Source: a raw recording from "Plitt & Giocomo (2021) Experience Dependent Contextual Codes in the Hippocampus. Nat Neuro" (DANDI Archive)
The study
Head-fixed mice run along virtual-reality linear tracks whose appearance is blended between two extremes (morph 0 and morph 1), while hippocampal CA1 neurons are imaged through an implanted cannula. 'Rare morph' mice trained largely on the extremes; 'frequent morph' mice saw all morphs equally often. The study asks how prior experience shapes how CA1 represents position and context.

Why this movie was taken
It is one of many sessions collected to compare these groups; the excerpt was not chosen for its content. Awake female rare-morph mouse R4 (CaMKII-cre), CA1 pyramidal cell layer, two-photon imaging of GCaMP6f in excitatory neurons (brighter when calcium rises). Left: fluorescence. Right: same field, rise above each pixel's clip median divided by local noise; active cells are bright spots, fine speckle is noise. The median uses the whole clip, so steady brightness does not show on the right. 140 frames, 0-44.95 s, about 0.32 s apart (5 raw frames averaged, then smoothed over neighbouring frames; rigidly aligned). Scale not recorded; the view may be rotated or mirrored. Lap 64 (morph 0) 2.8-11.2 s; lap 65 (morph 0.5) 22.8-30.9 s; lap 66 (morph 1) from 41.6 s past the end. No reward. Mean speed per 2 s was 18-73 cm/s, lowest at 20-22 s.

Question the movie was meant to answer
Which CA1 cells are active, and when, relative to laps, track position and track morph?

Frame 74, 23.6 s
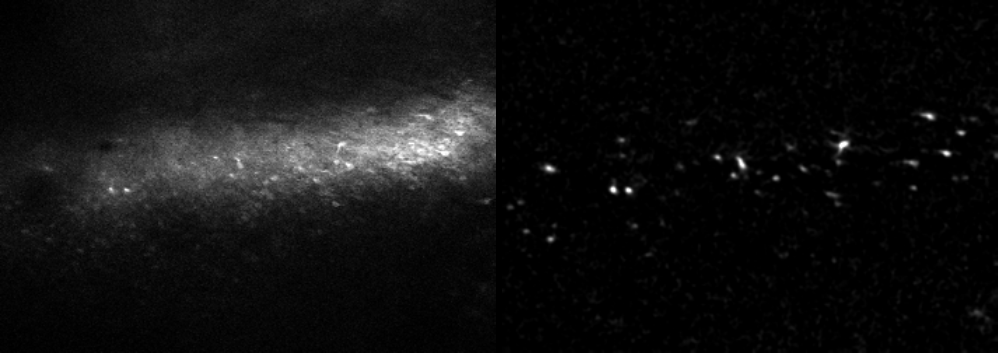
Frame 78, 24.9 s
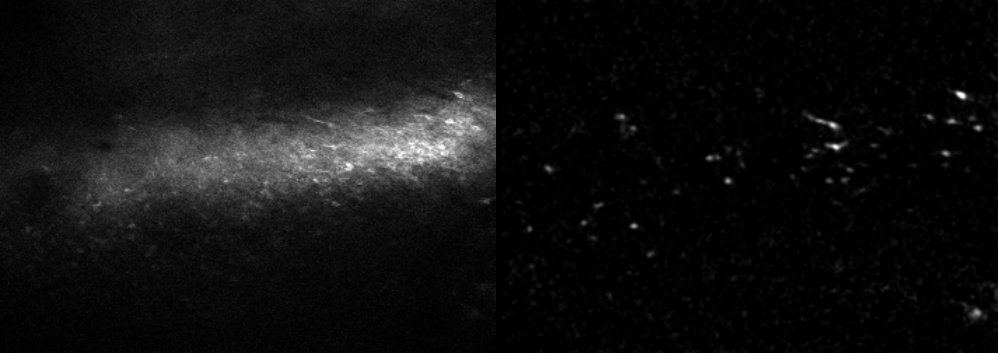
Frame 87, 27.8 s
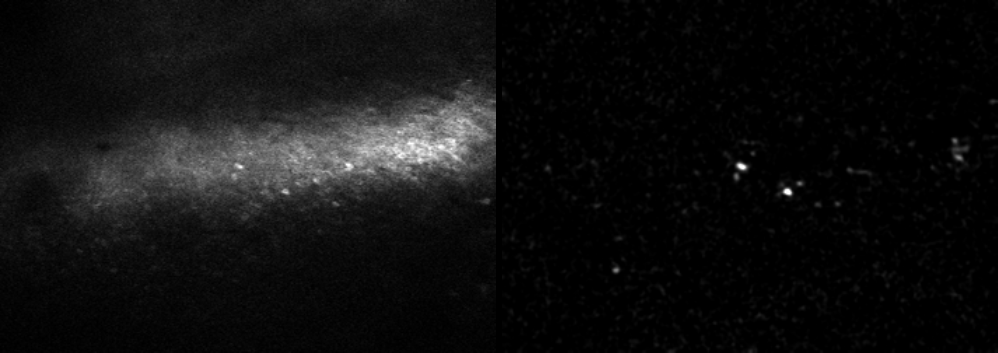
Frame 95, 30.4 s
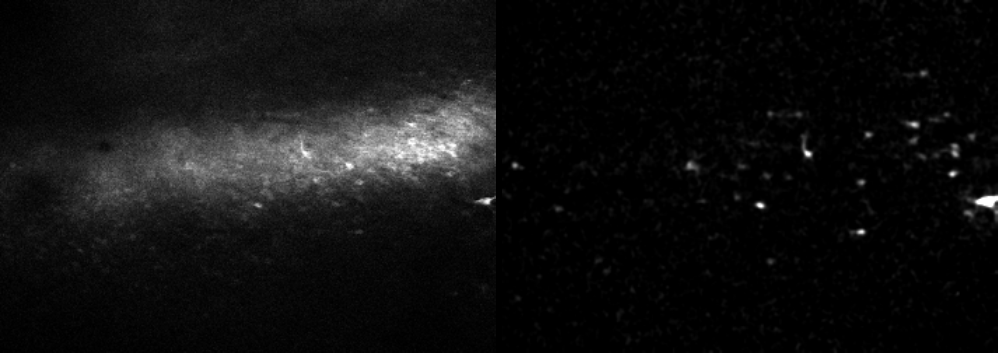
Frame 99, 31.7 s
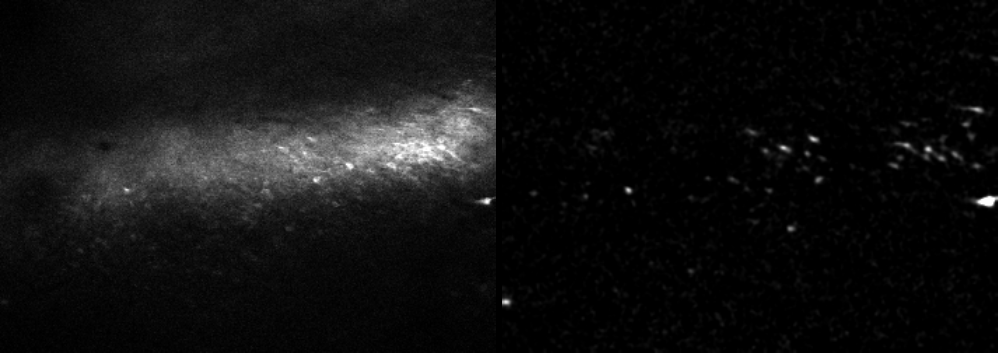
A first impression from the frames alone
Morph 0.5 and morph 1 laps call up the same opening sequence, which the morph 0 lap lacks. Individual cells return at matched times. At 23.6 s and 42.4 s (both about 0.8 s into the lap) the same elongated mid-layer structure is lit. Two somata beyond the dim end seen at 24.3 s are lit again at 43.7 s, and the lower-edge soma of 26.8 s is back at 45.0 s. The notes count 17 of 29 shared cells against about five expected by chance, with little match to lap 64. Place cells repeating on a shared map is the natural reading. If so, this rare-morph mouse may treat the midpoint track as the morph 1 context. Inference: one lap per morph cannot separate a categorical context choice from lap-to-lap instability or from the slower early running in lap 64.

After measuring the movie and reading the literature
Halfway track replays the cell sequence of one extreme
In one mouse, the brain cells active at the start of one lap on a halfway-blended virtual track were largely those active in a similar order on one of the two original tracks, while a lap on the other original track used different cells, and both sets could be recognised in other recordings of the same mouse.

What could not be tested comes first: no R4 clip holds two laps of morph 0 or two of morph 1, so whether same-morph laps match each other within this session is unknown, and the source paper could not be read.

On a track blended halfway between two familiar ones, this mouse's hippocampus opened the lap with cells that it used again, in similar order, on the morph 1 track. Of 259 cells, 23 were active in both openings (nine expected) and 19 of those 23 peaked within 25 cm. The population correlation between laps 65 and 66 was 0.38, against 0.02-0.03 between either and lap 64. Thresholds, cell choice, field position and focus do not account for it. Averaging and smoothing cannot connect laps 19 s apart.

The first reader rightly worried that one morph 0 lap might just be unstable. Another mouse justifies the caution: only one of three pairs of its morph 0 laps matched beyond 50 cm. Two further sessions of R4 view the same tissue, which gave a test. Lap 64 matched both of the 0-side laps available (2 of 2, after Holm correction). Laps 65 and 66 matched 0.5-0.75 laps in 8 of 10 pairs. One of nine cross-side pairs also passed, weakly (0.064). At the lap end, the one morph 1 reference matched 3 of 3 testable 0.5 laps, and the 0.25 lap of the same session matched none of them. So lap 64 carried a recognisable 0-side pattern.

Not everything is clean. One 0.25 lap, seen only at its end, resembles both sides. The 0.25 and 0 openings of session 529 do not match each other. Cross-session values are small, and in some openings barely exceed position-shifted values, so they identify cells better than order.

I infer two nearly unrelated maps, with the 0.5 laps seen here on the morph 1 side, at about 85%, for this mouse only. A choice or belief by the animal, its cause and any rule for 0.5 laps are untested; the displayed blend may also differ from nominal.

By recall, abrupt switching in rare-morph mice is the source paper's main result; papers that I opened cite it in that sense. The nearest opened study is PMC9065029, where CA1 groups intermediate shapes over weeks. Nothing here is new in principle. One lead remains: a single 0.25 lap matched the 0-side map only from about 225 cm onwards, which whole-session data could test.

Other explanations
1. Lap-to-lap instability or disengagement (about 8%). For: R1's third morph 0 lap leaves the shared map at about 50 cm with field structure little changed (0.945-0.966); 529's 0.25 and 0 openings fail to match; disengagement degrades CA1 codes (PMC9076532), and no lap here was rewarded. Against: lap 64 matches 2 of 2 0-side laps of another session, and laps 65-66, also unrewarded, match each other.
2. Speed or time since entry (about 2%). Against: time- and position-matched results agree; entry speed similar from the record's positions (about 68 v 61 cm/s to 80 cm), lap 64 slowing only later.
3. Graded code with 0.5 between the extremes (about 4%). For: 0.25 lap 86 resembles both sides, and 64-89 has a small match. Against: 64-65 is about 0, lap 65 matches neither 0.25 nor 0 lap of 529 (0.005, 0.000).
4. Imaging or display artefact (under 1%).
5. Compatible with the main reading, not testable: displayed morph of the nominal 0.5 lap lying towards 1; order of laps (0.5 and 1 adjacent, 0 earlier), only partly answered by cross-session matches.

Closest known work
Nearest paper opened: PMC9065029, Keinath et al. 2022 (passages). Same: CA1 calcium imaging of shapes morphed between two familiar environments, abrupt cells, sigmoidal attractor-like population response, context structure kept over weeks. Differs: freely moving mice, geometric shapes, one environment recorded a day, partly correlated maps. Left as new here: only a lap-by-lap example in virtual reality; no new principle.
PMC7282808, Sanders et al. 2020 (passages): reviews morph studies, with coherent responses to intermediates when the extremes remap fully; theory and rat enclosures.
PMC10328512, Low et al. 2023 (passages): model of context inference citing the source.
PMC9076532, Pettit et al. 2022 (passages): code degrades on disengagement; basis of rival 1.
PMC12510668 and PMC12229899 (passages): cite the source only.
PMC8893323, Plitt & Giocomo 2021: tried, not openable; by recall, the same effect in the same dataset.

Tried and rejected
Processing as a cause: 5-frame averaging and 1-2-1 smoothing spread signal only over about a second, so they cannot link laps 19 s apart; median subtraction hides steadily bright cells but cannot create a matched sequence; the right-panel scaling is not needed, since the left panel gives the same result. Excerpting does matter: 45 s with one lap per morph limits what can be concluded, lap 66 is cut at about 207 cm, and only its opening could be compared.
Also rejected: bright-cell or ROI selection bias, one-corner effect, focus change; a 64-65 match at a shifted position (maximum 0.041).
Measurements against my reading: 64-89 passes Holm (0.064) and 64-65 reaches 0.117 with ROIs chosen outside laps 65/66; 2 of 10 expected same-side cross-session pairs fail Holm; 66 v 0.25 lap 40 is 0.075 (p 0.009, Holm 0.09), as large as some same-side pairs; 65 v 66 matched positions show large moves in some shared cells; lap 86 ambiguous; 0.25 and 0 openings unmatched; and for several cross-session openings the match barely exceeds the best position-shifted value (66-90 0.124 v 0.114; 66-88 0.071 v 0.071), so cell identity is better shown than sequence order. Cell permutation treats ROIs as independent, and cross-session alignment is approximate (r 0.76-0.81). A check stopped at registration, redone in a check.

